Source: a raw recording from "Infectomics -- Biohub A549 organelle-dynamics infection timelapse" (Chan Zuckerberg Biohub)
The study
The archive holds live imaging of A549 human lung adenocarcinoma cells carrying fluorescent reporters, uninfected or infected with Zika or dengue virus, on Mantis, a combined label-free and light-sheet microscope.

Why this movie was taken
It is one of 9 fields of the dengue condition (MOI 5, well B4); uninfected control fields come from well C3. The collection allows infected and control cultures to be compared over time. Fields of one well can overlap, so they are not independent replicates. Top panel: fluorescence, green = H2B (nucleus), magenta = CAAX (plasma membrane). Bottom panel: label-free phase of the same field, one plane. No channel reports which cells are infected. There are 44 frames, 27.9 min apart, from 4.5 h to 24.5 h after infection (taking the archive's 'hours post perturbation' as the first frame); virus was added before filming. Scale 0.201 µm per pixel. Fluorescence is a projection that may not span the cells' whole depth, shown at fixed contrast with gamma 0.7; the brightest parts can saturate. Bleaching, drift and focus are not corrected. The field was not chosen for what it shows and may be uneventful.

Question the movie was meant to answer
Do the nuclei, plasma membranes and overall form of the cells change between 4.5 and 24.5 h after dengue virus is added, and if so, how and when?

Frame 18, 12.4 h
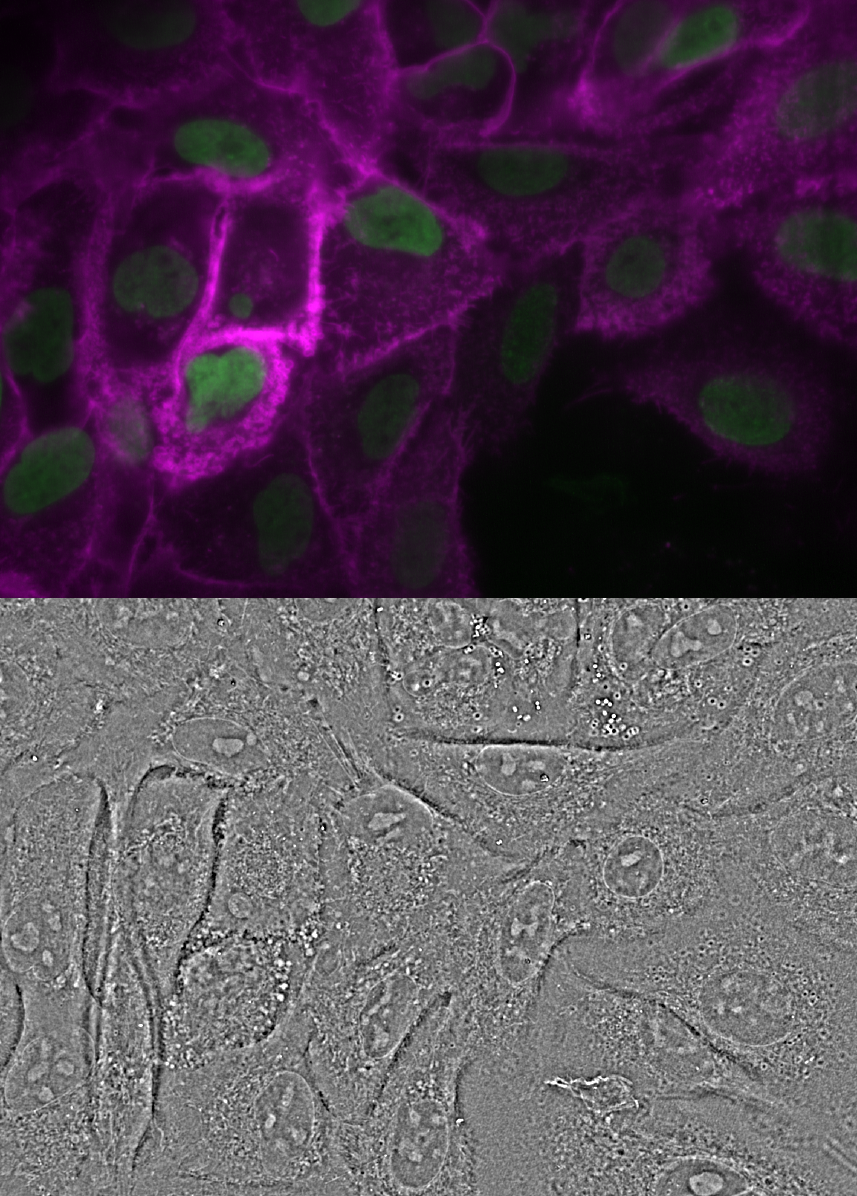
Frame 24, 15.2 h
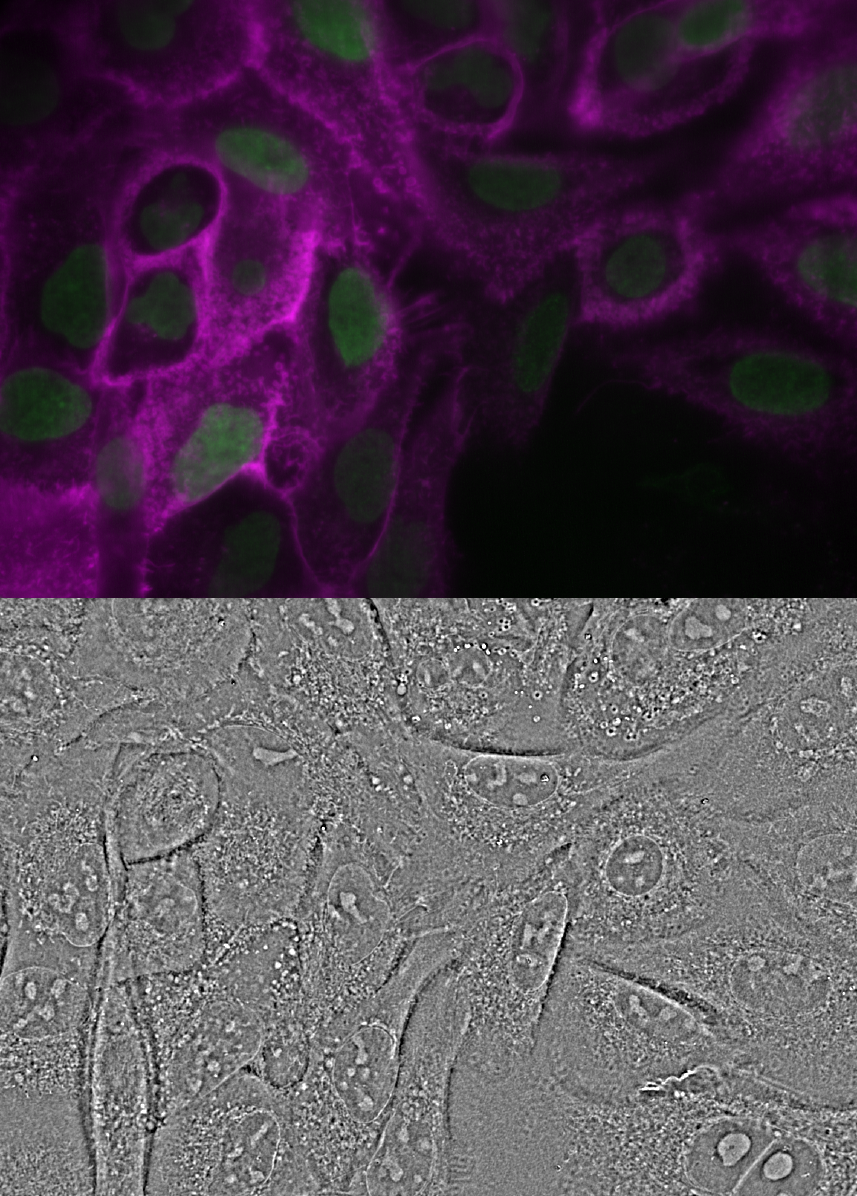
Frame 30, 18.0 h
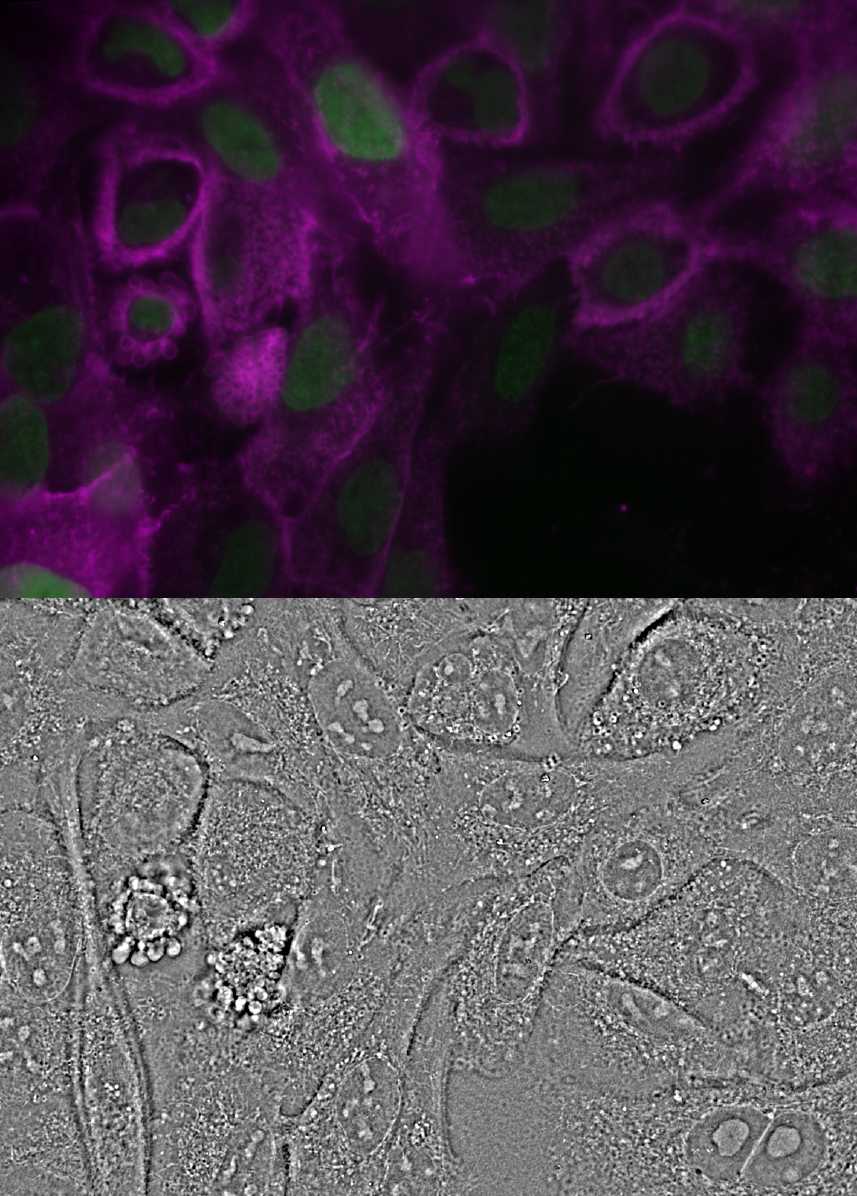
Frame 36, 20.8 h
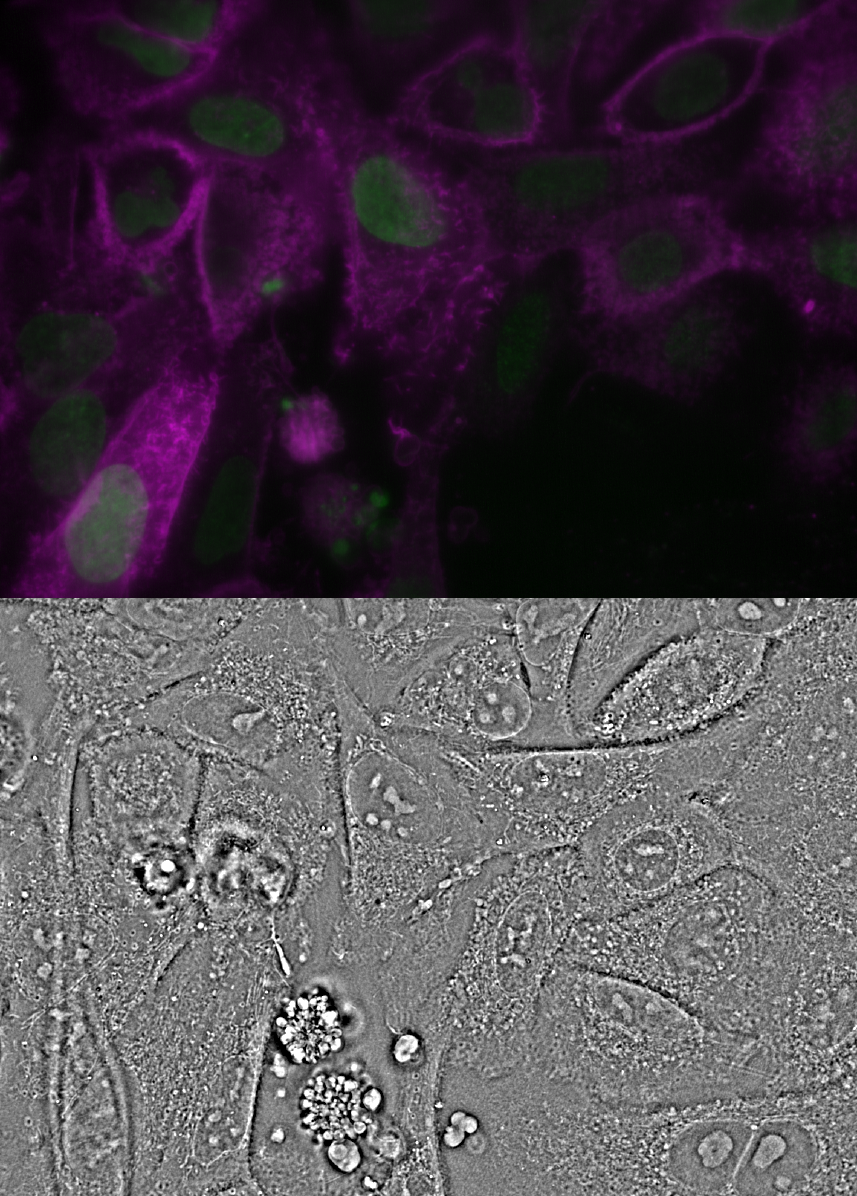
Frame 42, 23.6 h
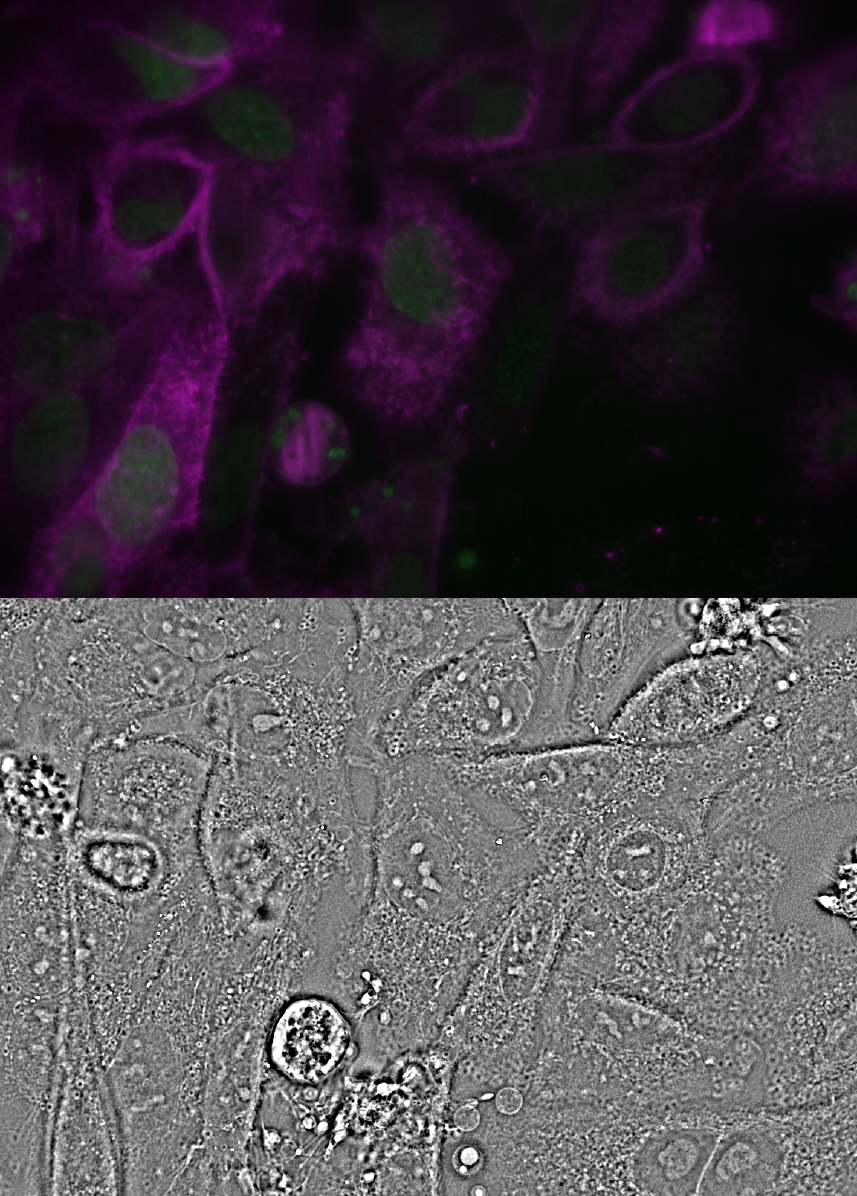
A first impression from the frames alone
A cell with almost no H2B stays spread for 13 h, and its micronucleus-like body may enlarge toward nuclear size. Seen: the daughter holds a round H2B body about 4 µm across at 12.4 h, which swells and fades through 16 h. From about 18.0 h a faint elongated H2B area, roughly 7 by 12 µm, is visible in this cell. Later the cell has a nucleus-sized oval that excludes CAAX and carries weak H2B. It keeps its borders to 24.5 h. Established: a micronucleus can import protein and swell, although many have fragile envelopes. Inference: the few chromosomes may have built a disproportionately large nucleus by drawing on import factors meant for a full genome. A neighbour's nucleus sliding underneath is the main alternative.

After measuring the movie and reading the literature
A tiny leftover nucleus swells, then fades
In one cell division that failed to share out the chromosomes, the daughter left with about 4% of the labelled chromatin stayed spread to the end of filming, while its tiny nucleus grew about as much as normal new nuclei do and then lost nearly all its label, and the sister with the rest died.

Not testable here: import, lamina, DNA content, height and spindle. One test came out against the reader's interpretation: nuclei of a normal division nearby grow about as much as the small body (2 of 2). Everything below rests on one event.

A very bright cell rounds at 11.0 h with clumped chromosomes. One frame later there are two blebbing cell bodies with all visible chromatin in one. Anaphase falls between frames, so failed segregation is inferred. The other daughter then shows a single round body with about 3.8% of the pair's H2B at 12.4 h.

The alternative of a neighbour's nucleus sliding beneath is excluded: the same body is followed by eye in every frame from 17 to 40. From 12.4 to 15.2 h its area grows from 18 to 42 µm² while integrated H2B stays flat. That looks like a new nucleus decondensing and enlarging. Two normal daughter nuclei grew 2.0- and 2.2-fold in a similar period against 2.3-fold here, though their cells are more rounded. The body never reaches ordinary size, and the 'nucleus-sized oval' is a CAAX-dark zone without distinct H2B. Relative to its sister its area is 15% or 25%, depending on the mask, where 11% would be proportional. With unknown heights this does not establish overgrowth.

The fade is the more unusual part. From frame 24 the body loses about 13-20% of its H2B per frame. None of seven other nuclei lost it as fast; their slopes were -0.003 to -0.083. Unreplaced bleaching fits, because early net decay in this field was comparable. Rupture, chromatin loss or a depth change remain possible. CAAX in the cell gives no clear sign of halted synthesis. A thin rim to frame 40 passes the 95% null level in 5 of 6 measured frames but never the null maximum, so a surviving envelope is only suggested.

The chromatin-poor cell keeps its borders to 24.5 h; its sister blebs and condenses at 17.5 h. With one pair, no causal meaning can be given to who survived, and many cells in this field die.

None of four other movies showed a similar event in sampled frames, which gives no rate. The record has no paper. The nearest opened study follows H2B micronuclei for up to 96 h and finds that most persist unaltered; others address micronucleus size and envelope. What remains new is one spontaneous example of a sole mini-nucleus followed from birth to loss of label. A link to dengue cannot be judged.

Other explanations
(a) A neighbour's nucleus sliding underneath: rejected, about 0.03; the same body is visible throughout and no other intact nucleus enters. 
(b) Ordinary post-mitotic growth with nothing special about the low chromatin content: about 0.6, favoured by the normal daughters; this overlaps the best explanation. 
(c) Flattening as the cell spreads: about 0.25; height is unmeasured in a projection. 
(d) Envelope rupture with chromatin or histone loss explains the fade: about 0.3. Against: no condensed remnant is seen. CAAX over the body is 0.38-0.57 of the surrounding ring in f28-f40, but low CAAX there could equally be cell thickness and does not prove a sealed envelope. 
(e) Focus or depth change explains the fade: about 0.15. The dip at f25-f27 coincides with more CAAX over the body, and the archive's projection may not span the cell's depth; neighbouring nuclei remain visible. 
(f) The late rim is apoptotic debris or a phagosome: about 0.25; the body was there before debris arrived at f32, but the rim itself is near the noise. 
(g) Dengue caused the failed division: cannot tell; no infection marker, one event.

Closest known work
Nearest opened: PMC7502055 (passages read), HeLa H2B-GFP filmed up to 96 h; most micronuclei persist unaltered, degradation and extrusion rare or never. Same: live H2B follow-up of micronuclei. Differs: the passages read do not describe a cell whose only nucleus is a micronucleus.
PMC8605325 (passages): micronucleus size follows chromosome length and correlates with lamin B1 and pore density; differs as above. 
PMC6505630 (passages): PtK1 micronuclei without the rupture or transport defects of other cells. 
PMC8080619 (passages): review; lagging chromosomes often lack pores and import. 
PMC9410708 (passages): fission yeast nuclear size set by osmotic balance, not DNA amount. 
PMC5797227 (passages): drug-induced monopolar cytokinesis, a possible route; the passages read do not state that one daughter lacks DNA. 
PMC7500557 (search abstract only): mass-enucleated cells can be studied; artificial. 
Left as new: one spontaneous example of a sole mini-nucleus followed from birth through growth and label loss.

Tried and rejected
Neighbour-nucleus rival: rejected by tracking. Disproportionate growth: tested against a normal division and not supported. A check failed on a wrong seed and was rerun as a check. Automatic tracking failed at f31. Rim test: marginal. CAAX as a sign of halted synthesis: a fixed box fell from 246 to 103 as the field fell from 103 to 43; a ring moving with the body fluctuated, 2.36 of the field mean at f18, 1.42 at f22, 2.76 at f26 and 1.46 at f40. Neither decides. A search for live micronuclei in other cells found no clear comparator. A search for dengue and mitotic defects gave no match in its results.
Could processing create it? Swelling: gamma was inverted and size taken at each frame's own half-maximum, so fixed display contrast does not explain it, but a projection can confuse flattening with growth. Fade: depth or focus could contribute. Frames 28 min apart hide anaphase, so the 'no segregation' reading rests on before-and-after frames.

